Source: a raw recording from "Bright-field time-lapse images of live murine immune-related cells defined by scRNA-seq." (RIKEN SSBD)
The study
The depositors filmed single live mouse cells, then isolated each with an automated cell picker and profiled it by single-cell RNA sequencing, which gave its type. One set covers three cell lines (T cell, leukemia, hematopoietic progenitor), the other primary blood CD4+ T, CD8+ T and B cells.

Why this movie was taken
It is one of many recordings pairing a cell's appearance with its sequenced type; it was not chosen for a particular event. This cell was typed as the hematopoietic progenitor line, imaged in a mixture of the three lines (inferred from the file name). Greyscale bright field, Nikon Ti2-E, 20x objective, one focal plane; there is no marker, and brightness is optical contrast that depends on focus. 30 frames, 1 min apart, 0 to 29 min. The field is a 32 x 32 µm crop, enlarged 4x (bicubic) to 0.08 µm per pixel, so fine detail is limited. The crop appears re-centred on the cell in each frame (inferred), so travel cannot be measured. No treatment or control is recorded; medium, temperature and substrate are unknown.

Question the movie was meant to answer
No specific question is recorded; what do this cell's outline, surface and internal texture look like over 29 min, and do they change?

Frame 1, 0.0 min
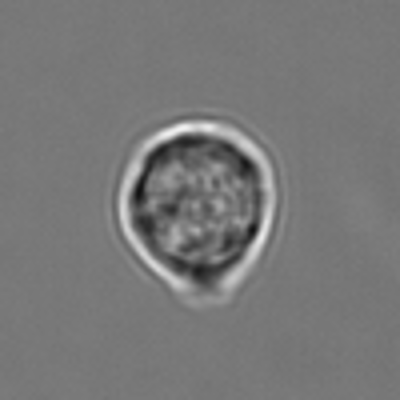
This is a single mouse hematopoietic progenitor-line cell, typed by sequencing after filming. Cells of this kind usually grow in suspension, with a large nucleus, a thin shell of cytoplasm packed with mitochondria and vesicles, and an actomyosin cortex under the membrane. Cortical tension rounds the cell. Where the cortex weakens or detaches, pressure can push out a bleb, and where actin polymerises against the membrane, a ruffle or pseudopod can form. The recording asks how stable the outline, surface and interior are over half an hour, with no stimulus recorded.

At the start the cell is intact and already polarised: a rounded body about 12 µm across tapers at one pole into a short, blunt, pale protrusion, giving a pear shape. The protrusion lacks the granular texture of the body, so it is probably thin and largely free of organelles. It could be a pseudopod, a uropod-like rear or a bleb, and one frame cannot tell these apart or show which way the cell would move. Elsewhere a smooth, continuous rim suggests a taut surface. The mottled interior fits organelles overlying the nucleus, but no nuclear boundary can be assigned with confidence, and nothing suggests lysis or fragmentation.

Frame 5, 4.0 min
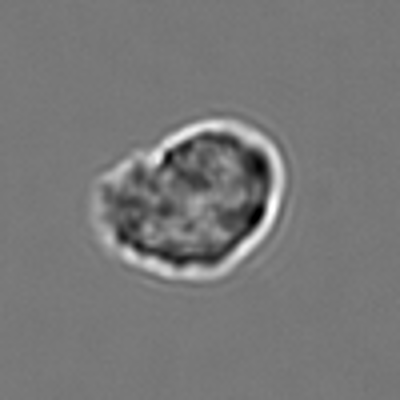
The progenitor is actively remodelling its cortex, replacing the small blunt tip with a broad protrusion within four minutes. The tip shortens in the first minute as the cell becomes oval. By 2 min a wider lobe bulges beside its former site and the adjacent flank indents. By 3 to 4 min the lobe lies farther round the cell, which is now about 15 µm long, with a notch where lobe meets body. Either the protrusive site shifted along the cortex or the whole cell turned; the frames cannot separate these.

Unlike the pale first tip, the lobe is granular, so cytoplasm and probably organelles have entered it. Its uneven edge and persistence over at least two frames favour an actin-driven pseudopod over a simple bleb, which in other cells is usually smooth and short-lived, though pressure may help fill it. The opposite side stays smooth and rounded, probably under actomyosin tension and housing the nucleus. Locomotion cannot be judged from this re-centred crop.

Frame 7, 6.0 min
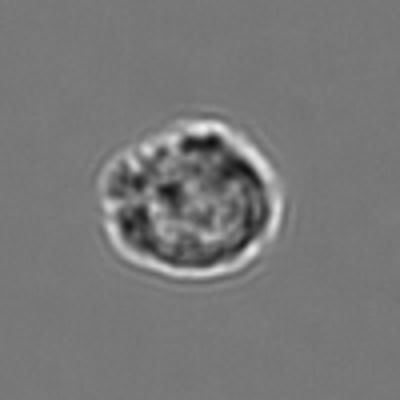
The progenitor is drawing its lobe back into the body and becoming rounder, after its cortex briefly deformed at a second site. At 5 min the lobe still stands out, but the previously smooth body bulges into an angular shoulder and the notch becomes a longer, kinked indentation. Remodelling is therefore not confined to the lobe. By 6 min the lobe is a low bulge, the indentation has nearly filled out, and only a blunt corner remains of the shoulder.

The uneven, beaded margin along the former indentation could be membrane folds or small ruffles left as the surface is reshaped. Cortical contraction, with loss of protrusive actin, probably drives the rounding, though a turn or tilt of the cell could contribute. The lobe's gradual decline over minutes still fits a pseudopod better than a single bleb.

Inside, dark patches have rearranged and faint arcs follow the side opposite the lobe. These could mark the nuclear edge, but focus fringes could look the same.

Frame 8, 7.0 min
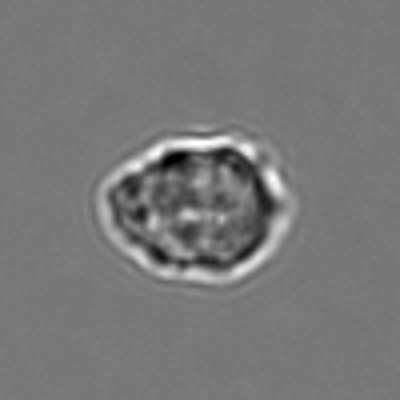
The progenitor has not continued to round up. Its cortex now deforms around most of the circumference, making the cell slightly longer and narrower. The former lobe has merged into a tapered end with a continuous margin, and the beaded folds beside it have largely smoothed out, so that surface has probably been drawn taut or absorbed into the new shape. Dark granules remain in the taper, so cytoplasm still fills it.

The opposite side, smooth until now, has become angular, with a blunt corner and a faint, pale bump just outside a gap in the bright rim. This could be a small new bleb or a thin ruffle, and one frame cannot decide. The flattened, scalloped flanks suggest uneven cortical tension, although a tilt or roll of the cell could add to the change.

The faint internal arcs have gone, which weakens their reading as a nuclear edge and favours a focus effect.

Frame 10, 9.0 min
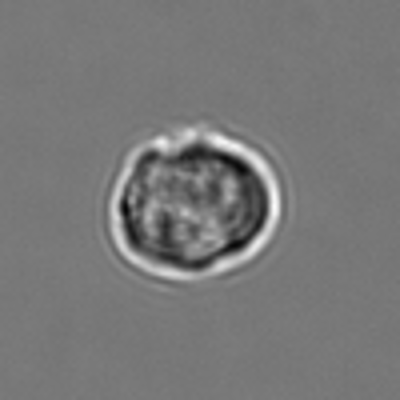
The progenitor is resuming its rounding and gathering its irregular surface into one small patch. By 8 min the angular pole has become a smooth arc and its faint bump has gone. Such a short life fits either a small bleb or a ruffle. The taper meanwhile broadens into a blunt end with a beaded margin. By 9 min the taper has gone and the cell is nearly round, about 13 µm across, so the elongation at 7 min was a brief interruption.

Cortical tension probably pulls most of the surface smooth. A rounder cell needs less membrane to enclose the same volume, so the surplus may be folding up at the notched, knobbly patch now on one side. Local ruffling or a retracting protrusion could look the same. This patch may be new, or the 8 min beaded margin carried round as the cell turned.

Several parallel arcs reappear inside the smooth side, following the rim, which again favours focus fringes over a nuclear edge.

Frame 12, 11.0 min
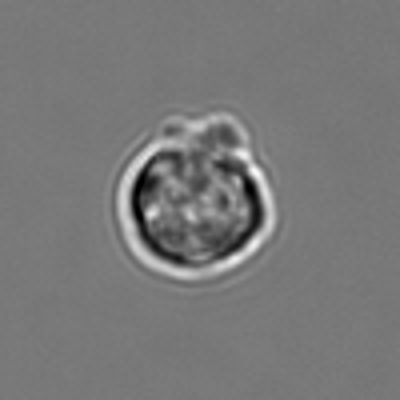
The progenitor interrupts its rounding and pushes out a new two-lobed protrusion, showing that the round state is brief. At 10 min the notched patch has largely evened out, but faint, low bulges lie along one flank where the rim is uneven or broken, so the surface was not uniformly taut. By 11 min two adjoining lobes, together about 7 µm wide and 2–3 µm tall, stand out from a smooth, nearly circular body.

Their rounded outlines and appearance within a minute fit blebs better than the earlier, more persistent pseudopod: contraction of the body probably raised pressure and drove cytoplasm out where the cortex was weak. Broad ruffles remain possible. The grey material in the larger lobe seems continuous with the body through a gap in the rim, while the rim still runs beneath the smaller one. That could be old cortex left at a bleb base, or simply a lobe overlapping the body. A turn may also have brought existing bulges into profile.

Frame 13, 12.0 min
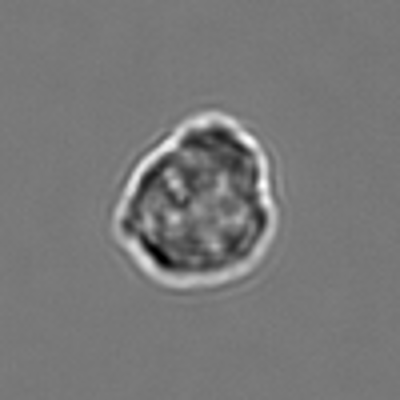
The progenitor is merging its two lobes into a single broad, blunt dome while the rest of its cortex loses its round shape. The notch between the lobes has gone, and so has the rim that ran beneath the smaller one. Dark, textured cytoplasm now fills the dome without a visible boundary. The lobes have lost their separate outlines, but the dome still reaches as far from the body's centre as they did, about 7 µm, on a wider base. A full bleb cycle, in which cortex rebuilt under the membrane pulls the bleb back within a minute or two (PMC4632591), therefore does not fit well. Lobes filling and fusing at one site fit better; fused ruffles, or a turn that put one lobe behind the other, would look similar.

The body, nearly circular at 11 min, is now angular: one flank is straightened, the other is slightly indented below the dome, and a small corner holding a dark granule or fold juts out opposite that indentation. Tension is therefore probably uneven around the whole cell, as at 7 min. The heavy dark inner band has also broken up, probably because the edge is less evenly curved, although a focus shift could contribute. The rim remains continuous, with no sign of lysis.

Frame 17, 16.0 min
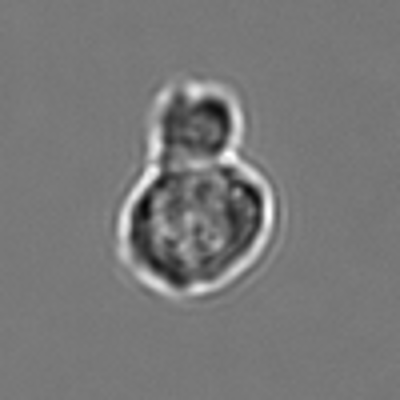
The progenitor builds its dome into a large protrusion, now about 7 µm wide and 6 µm long, joined to the body by a broad neck; the whole cell reaches about 17 µm. By 13 min the dome is a dark lobe beside an indented flank, and by 14 min it projects clearly from a smooth, oval body. At 15 min the protrusion is a pale, ragged fringe beyond a gap in the rim, probably thin ruffles or short spikes driven by actin, though a focus change could exaggerate the switch. By 16 min it is bounded by a rim again, with a dark, rounded lobe beside a thinner strip.

Cytoplasm has probably been squeezed into the lobe by body contraction: between 15 and 16 min the lobe's projected area roughly triples while the body's falls by nearly a tenth. The pale band at the neck could be constricting cortex or overlap. The intact outline argues against lysis at 15 min, and nothing establishes division. Growth from the same region over four minutes suggests that the dome began a persistent protrusion, possibly combining actin and pressure.

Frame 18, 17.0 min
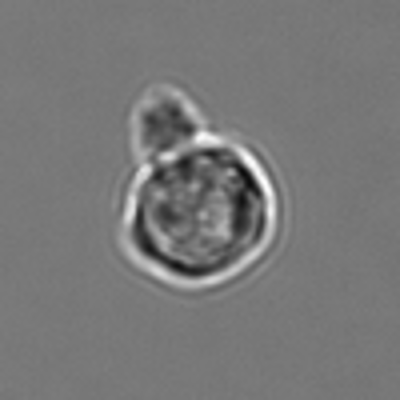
The progenitor narrows its protrusion without yet shortening it, while its body becomes rounder. The dark, rounded lobe of 16 min is gone. What remains is about 5 µm wide, greyer and tapered, with a fainter rim, and its projected area has fallen by about a third; its tip still lies more than 10 µm from the centre of the body. The body changes from an oval to a nearly round shape about 12 µm across, but its outline encloses no more area than before. Some cytoplasm may have flowed back as protrusive actin was lost or the lobe's cortex contracted, but the body gives no clear sign of receiving it. A turn or tilt that showed a narrower side of the lobe and moved it out of focus could explain as much.

The pale band at the neck has become a bright rim across most of the base, with a small gap at one end. This fits cortex closing over a withdrawing protrusion, or simple overlap; the gap does not prove an open connection. No furrow advances into a cleavage, so nothing points to division. The far side has smoothed, and arcs again follow its rim, as in earlier round phases.

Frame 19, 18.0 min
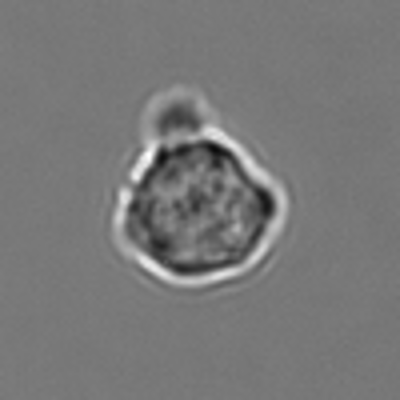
The progenitor keeps withdrawing its protrusion, but its body stops rounding, so retraction and rounding are not tightly coupled. The remnant shortens from about 6 to 4 µm and changes from a granular taper to a small, blurred knob. Cytoplasm has probably continued draining into the body as the lobe's cortex contracted. The blur suggests the knob has also left the focal plane, so a tilt could explain part of the shortening and its lost texture.

The body widens to nearly 14 µm and becomes polygonal, with straightened flanks meeting at a blunt, dark-filled corner on one side. As at 7 and 12 min, this fits uneven cortical tension, and returning cytoplasm may be pushing out a weaker stretch. A small break in the rim on the opposite flank could be a fold or kink; the cell shows no sign of leakage. The internal arcs vanish as the round outline is lost, again favouring an optical origin.

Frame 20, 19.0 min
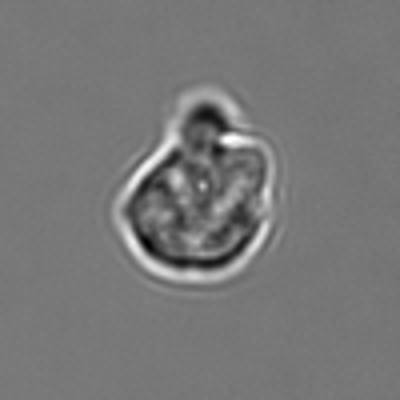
The progenitor has stopped withdrawing its knob and is bulging at a second site right beside it. The knob is still about 4 µm wide and 3–4 µm long, but it is now sharp, dark-tipped and continuous with the body through an open neck. Its blur at 18 min was therefore largely defocus, and the rim across its base at 17–18 min was more likely overlap than cortex closing over it.

On the neighbouring flank, a smooth, rounded shoulder about 6 µm long replaces the straight edge and dark-filled corner, with a deep notch separating it from the knob. Its thin, even margin and appearance within a minute suggest pressure pushing cytoplasm out under a weakened cortex, as in a broad bleb. The rim kinks where the shoulder rejoins the body, perhaps marking its base. A roll of the cell could also have brought this surface into profile.

The opposite side is a smooth arc again, probably under tension, and the earlier break in the rim has gone, fitting a transient fold.

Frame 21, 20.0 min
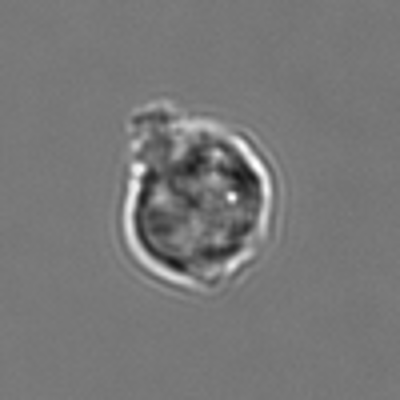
The progenitor absorbs its shoulder into a rounder body while the knob becomes a ragged patch of surface. The notch beside the shoulder has gone and that flank is now one smooth arc, so the bulge lasted only about a minute. That fits a broad bleb pulled back by rebuilt, contracting cortex, or a roll that took it out of profile.

The knob's smooth, dark tip has given way to a beaded, uneven margin projecting about 3 µm. The protrusion still reaches as far from the body's centre as it did a minute ago, nearly 9 µm, and covers about the same area, so its surface has changed more than its size. Actin ruffles, as suspected at 15 min, or slack membrane thrown into folds would both look like this. Roughly opposite, the rim breaks beside a low corner, perhaps a small bleb or fold, with no sign of lysis.

A refractile granule, possibly a lipid droplet or vesicle, is now off-centre and sharper. If it is the same one, it and the knob shifted in opposite senses around the body, so a flat turn alone cannot explain the change; internal flow or a roll must contribute.

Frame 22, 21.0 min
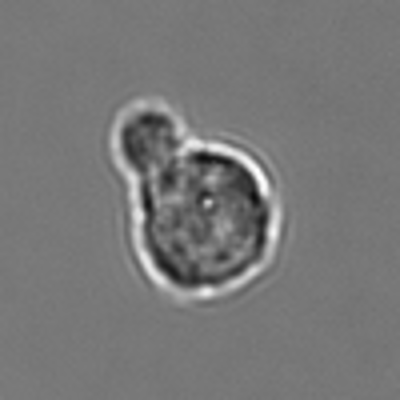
The progenitor fills its ragged patch into a smooth, rounded lobe, about 5 µm wide and 5–6 µm long, beside a body that stays about 12 µm across. The lobe's projected area nearly doubles within a minute, its texture is granular and no rim crosses its neck, so cytoplasm has probably flowed in. The even margin favours pressure-driven inflation. The body's outline does not measurably shrink, however, so contraction squeezing cytoplasm out of it is not shown in this view; the lobe may have drawn on depth that the single plane hides, or a roll may have brought more of it into profile.

The protrusion has persisted on the same side of the cell. A ragged fringe also preceded a rimmed lobe at 15–16 min, so the ragged form may be a slack or tilted phase of a recurring protrusion.

The low corner opposite has smoothed out, fitting a transient bleb or fold. The refractile granule, if the same one, has moved about 2 µm toward the cell's centre and gained a dark ring, which probably reflects a change in depth.

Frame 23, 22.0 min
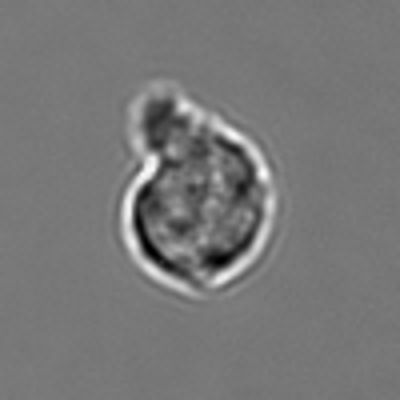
The progenitor keeps its protrusion but broadens its junction with the body, so the 21 min inflation was not followed by pinching off or full withdrawal. The lobe is still about 5 µm wide, but it now leans toward the opposite flank and merges with it along a sloping, beaded margin, while a deep notch opens where the other flank had been almost straight. Cytoplasm and cortex could be redistributing around an open neck, with the beads as small folds or ruffles. A roll is at least as likely, because the lobe's edge has blurred and the bright granule has disappeared. A dark spot near its former place could be that granule at another depth.

Opposite the lobe, the smooth body has drawn into a shallow point with a break in the rim. This suggests a fold or uneven tension. A similar corner lay roughly opposite at 20 min, so that region may deform repeatedly, although rolling prevents matching the exact site.

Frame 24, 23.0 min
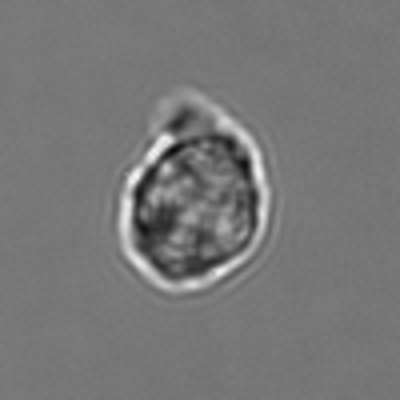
The progenitor is withdrawing its lobe's contents, leaving a low, pale cap about 6 µm wide and 4 µm tall. The deep notch has opened into a nearly straight flank, and the granular texture that filled the lobe is reduced to one dark streak. Cytoplasm and organelles have probably moved back into the body as the lobe's cortex contracted, leaving a thin remnant like the pale tip at 0 min. The cap is blurred, though, so a roll that carried the lobe out of focus could mimic much of this.

A dark, curved band now separates the cap from the mottled body where the two merged a minute ago. It could mark cortex or the edge of the organelle-rich interior, but it continues the dark fringe inside the rim, so it does not prove that the neck has closed.

The opposite point has become a blunt curve with a continuous rim, fitting a transient fold. The flanks remain faceted, suggesting that tension is still uneven.

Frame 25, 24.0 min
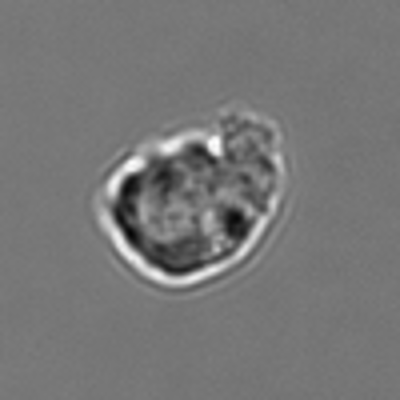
The progenitor shows a granular protrusion again, about 5 µm wide and nearly 5 µm long, so the 23 min withdrawal was partial or only apparent. The protrusion now lies about 50° farther round the cell. A turn of the whole cell would account for much of the outline, including the smooth flank on one side of the lobe, but the interior pattern cannot confirm it, and the protrusive site may have shifted instead. The dark band at the base is gone and fine texture runs from lobe to body, so it was not a closed neck. One side meets the body at a sharp notch, while the other runs smoothly into the flank.

The lobe's beaded margin and weak edge contrast suggest a thin, ruffled, probably actin-supported sheet, unlike the smooth, inflated lobe at 21 min. Cytoplasm may have flowed back in, but a roll bringing the lobe into focus could explain much of its reappearance within a minute.

Beyond the notch, the flank's rim has broken into bright segments, and a low corner has formed, fitting folds under uneven tension. A dark body and small bright granules now lie near the flank below the lobe. They could be vesicles or droplets newly in focus; neither proves organelle transport.

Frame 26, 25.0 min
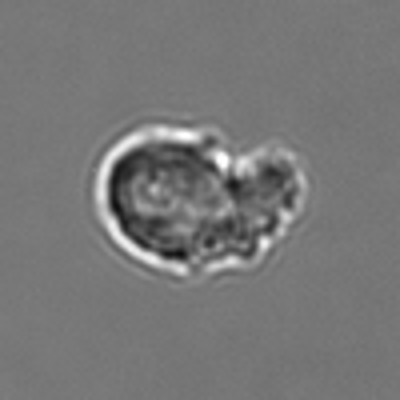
The progenitor turns as a whole and sharpens its polarity, with a smooth, rounded body about 11 µm across at one pole and a ruffled lobe at the other. The lobe and the body's interior pattern both shift about 40° in the same sense, and the bright bead at the notch keeps its place beside the lobe, so this is mainly a flat turn of the cell rather than a new protrusive site. The lobe is about 6 µm long and 8–9 µm across its base, with little change in area, and the cell is nearly 17 µm long. The faceted body and its broken rim have smoothed into an arc, probably as cortical tension evened out there. Scalloped, dark-edged folds along one side suggest actin ruffles or slack membrane.

The lobe meets the body at a deep notch on one flank and a gap in the rim on the other; a tiny bump beside the notch may be a bleb or fold. A faint curved line crosses between them. It could be the nuclear edge or overlapping body surface, and is harder to dismiss as a rim fringe than earlier arcs, but granular material on both sides argues against a closed neck. A smaller dark granule near the gap lies close to where the turn would have carried the large dark body, so it may be part of it or the same object at another depth.

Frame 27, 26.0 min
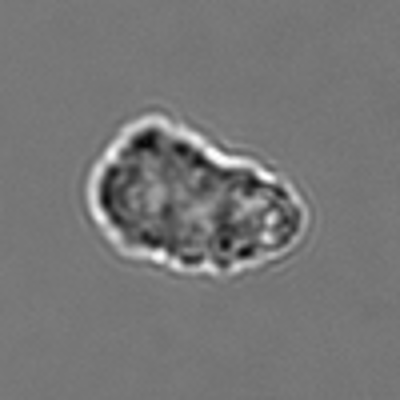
The progenitor merges its body and lobe into one continuous wedge instead of withdrawing the lobe. It lengthens by about 1 µm, to its longest so far, while the deep notch opens into a shallow dip, the gap in the rim closes over, and the lobe's scalloped edge becomes a smooth, tapered end. The neck has probably widened as cytoplasm spread between the two parts, drawing slack folds taut, much as at 7 min. A roll could also hide the notch.

The body loses its smooth arc and becomes angular, with a blunt corner beside the far pole and a beaded flank between body and taper. Tension is therefore probably uneven around the cell. The body pole is still the wider end, and its width has hardly changed, so the outline does not show where contraction is acting.

The curved line across the cell has vanished, which weakens its reading as a nuclear edge and favours overlapping surface at the notch. Bright granules now sit in the taper, perhaps vesicles carried in or brought into focus. A dark granule near the former gap may be the 25 min one, but the match is uncertain.

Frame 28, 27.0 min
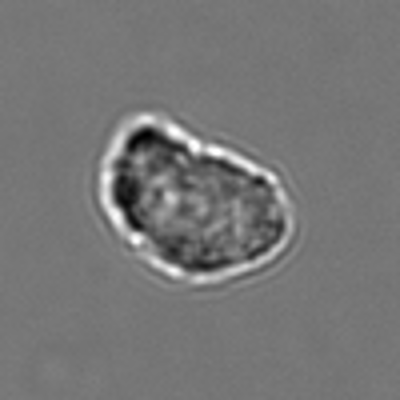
The progenitor shifts its bulk toward the former taper. Its widest part, about a third of the way from the old body pole at 26 min, now lies just past the middle of the cell. The taper has filled into a broader, blunt end with a smooth rim, while the opposite pole, once the bulky body, has narrowed to an angular cap, so the two ends are now similar in width. The cell shortens by more than 1 µm, to about 16 µm. Contraction around the old body pole has probably pushed cytoplasm through the open neck. A roll could also change which end looks wider.

Two small kinks, each with a bright bead and a weak or broken stretch of rim, face each other across the cell at the base of the narrow cap. The dip and opposite bead of 26 min lay 2–3 µm farther from that pole, so a shallow cortical waist may be moving toward it, though new folds would look the same. No furrow deepens to suggest division.

The beaded flank has smoothed, probably as swelling drew its folds taut. The taper's bright granules are no longer distinct, so they have dispersed or left focus.

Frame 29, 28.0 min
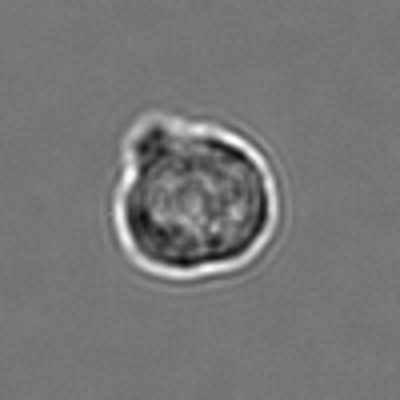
The progenitor rounds up again, emptying most of the narrow cap into the body and leaving a small knob at that pole. The body becomes a nearly circular outline about 12–13 µm across, while the cap, roughly 9 µm wide a minute ago, is replaced by a knob about 4–5 µm wide and 2 µm tall. This supports my 27 min idea that cortical contraction around that pole was pushing cytoplasm toward the other end, with the waist sliding toward the tip. A roll bringing a different profile into view could look similar.

The knob still holds a few dark granules, perhaps trapped vesicles, and no rim crosses its base, so it probably remains open to the body. Its pale, blurred edge fits a thin or defocused remnant. A shallow dent on the far side shows that rounding is incomplete.

Concentric arcs return along the smooth flanks, again tracking roundness as focus fringes would. The opposing kinks are gone except for one concave flank beside the knob, further weakening any case for division.

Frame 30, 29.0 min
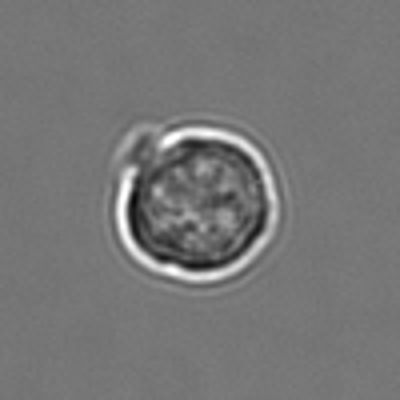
The progenitor ends the recording in another round phase, with its protrusion reduced to a thin remnant. The body is now almost circular, still 12–13 µm across, and the knob has become a pale, blurred flap 1–2 µm tall over a gap of about 3 µm in the rim. Its dark granules are gone, so they have probably moved into the body as the cortex contracted, or left focus. The flap could be slack membrane or a thin actin ruffle, and the gap may reflect its overlap with the rim rather than an opening; the intact body argues against lysis.

The opposite dent has shrunk to a small kink. If it is the same fold, it and the flap shifted in opposite senses, so a flat turn alone cannot explain the change.

Over 29 min the cell alternates between rounding and protruding, repeatedly regaining a compact body. That favours reversible cortical remodelling, with rolling contributing, over progressive damage or division. Its mottled interior changes too, but no organelle can be followed reliably.

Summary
This hematopoietic progenitor repeatedly alternates between a compact, rounded body and a polarised form with one main protrusion. Actomyosin tension probably rounds the body and drives cytoplasm toward weaker stretches of cortex, while actin may support the ruffled lobes; neither was labelled. The cell starts pear-shaped with a pale tip (0 min), forms a broad granular lobe (3–4 min) and is nearly round by 9 min. Two small lobes appear at 11 min, merge at 12 min and are followed by a large protrusion (16 min) that loses about half its projected area by 18 min. A bulge beside the remaining knob lasts about a minute (19 min). A protrusion persists on the same side of the body until 23 min, switching between ragged, smooth and pale forms (20–24 min). The cell then turns about 40° with its ruffled lobe (24–25 min) and reaches its greatest length, about 17 µm (26 min). Its bulk then appears to move toward the former taper (27 min), and it ends nearly round with a thin flap (28–29 min). The volume estimated from the outline, assuming symmetry about the long axis, varies by only about 6% with no clear trend. The round phases show no clear loss of this volume, so contents are probably redistributed rather than just hidden by rolling, although rolling probably adds to many of the changes.

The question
The movie answers this partly. The outline clearly changes, from pear-shaped (0 min) to round with lobes (11 min), knobbed and shouldered (19 min), elongated with a ruffled lobe (24–25 min) and nearly circular (29 min). The surface also changes, with smooth arcs, notches, beaded folds and corners often lasting only a minute or two. The interior stays mottled. Its pattern turns with the lobe once (24–25 min), but it usually changes too much between frames for organelles to be followed or the nucleus identified. The cell shows no lysis or division. Two other progenitor-line recordings stay more compact, one almost smooth and one with small, brief bumps, and neither forms a protrusion as large as this one. Three cells cannot show how common this behaviour is, and the crop cannot show whether it is locomotory or a response to culture or imaging conditions.

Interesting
1. The protrusion changes between ragged and smooth, inflated forms (15–16, 20–21, 24 min). One site may alternate between actin ruffling and pressure-driven filling. Confidence is low to moderate, because rolling or focus could mimic it. Fast 3D imaging of F-actin and membrane, with Arp2/3 or myosin II inhibition, would test this.

2. A shallow waist seems to approach one pole as bulk moves away from it (26–28 min). It could be a travelling contractile zone; in swimming Drosophila fat body cells, actomyosin waves travel to the cell rear and deform the cell (PMC12148041). Confidence is low, since new folds would look the same. Live myosin II imaging and cell tracking in the uncropped field would show whether such a zone exists and accompanies movement.

3. Beaded folds appear and smooth out as the cell changes shape (5–9, 25–27 min). They may store membrane for the next protrusion, as surface wrinkles do in neutrophils (PMC5575107). Confidence is moderate for folding and low for storage. Membrane labelling with 3D surface-area measurement, or mild hypotonic swelling to unfold the reserve, would test it.

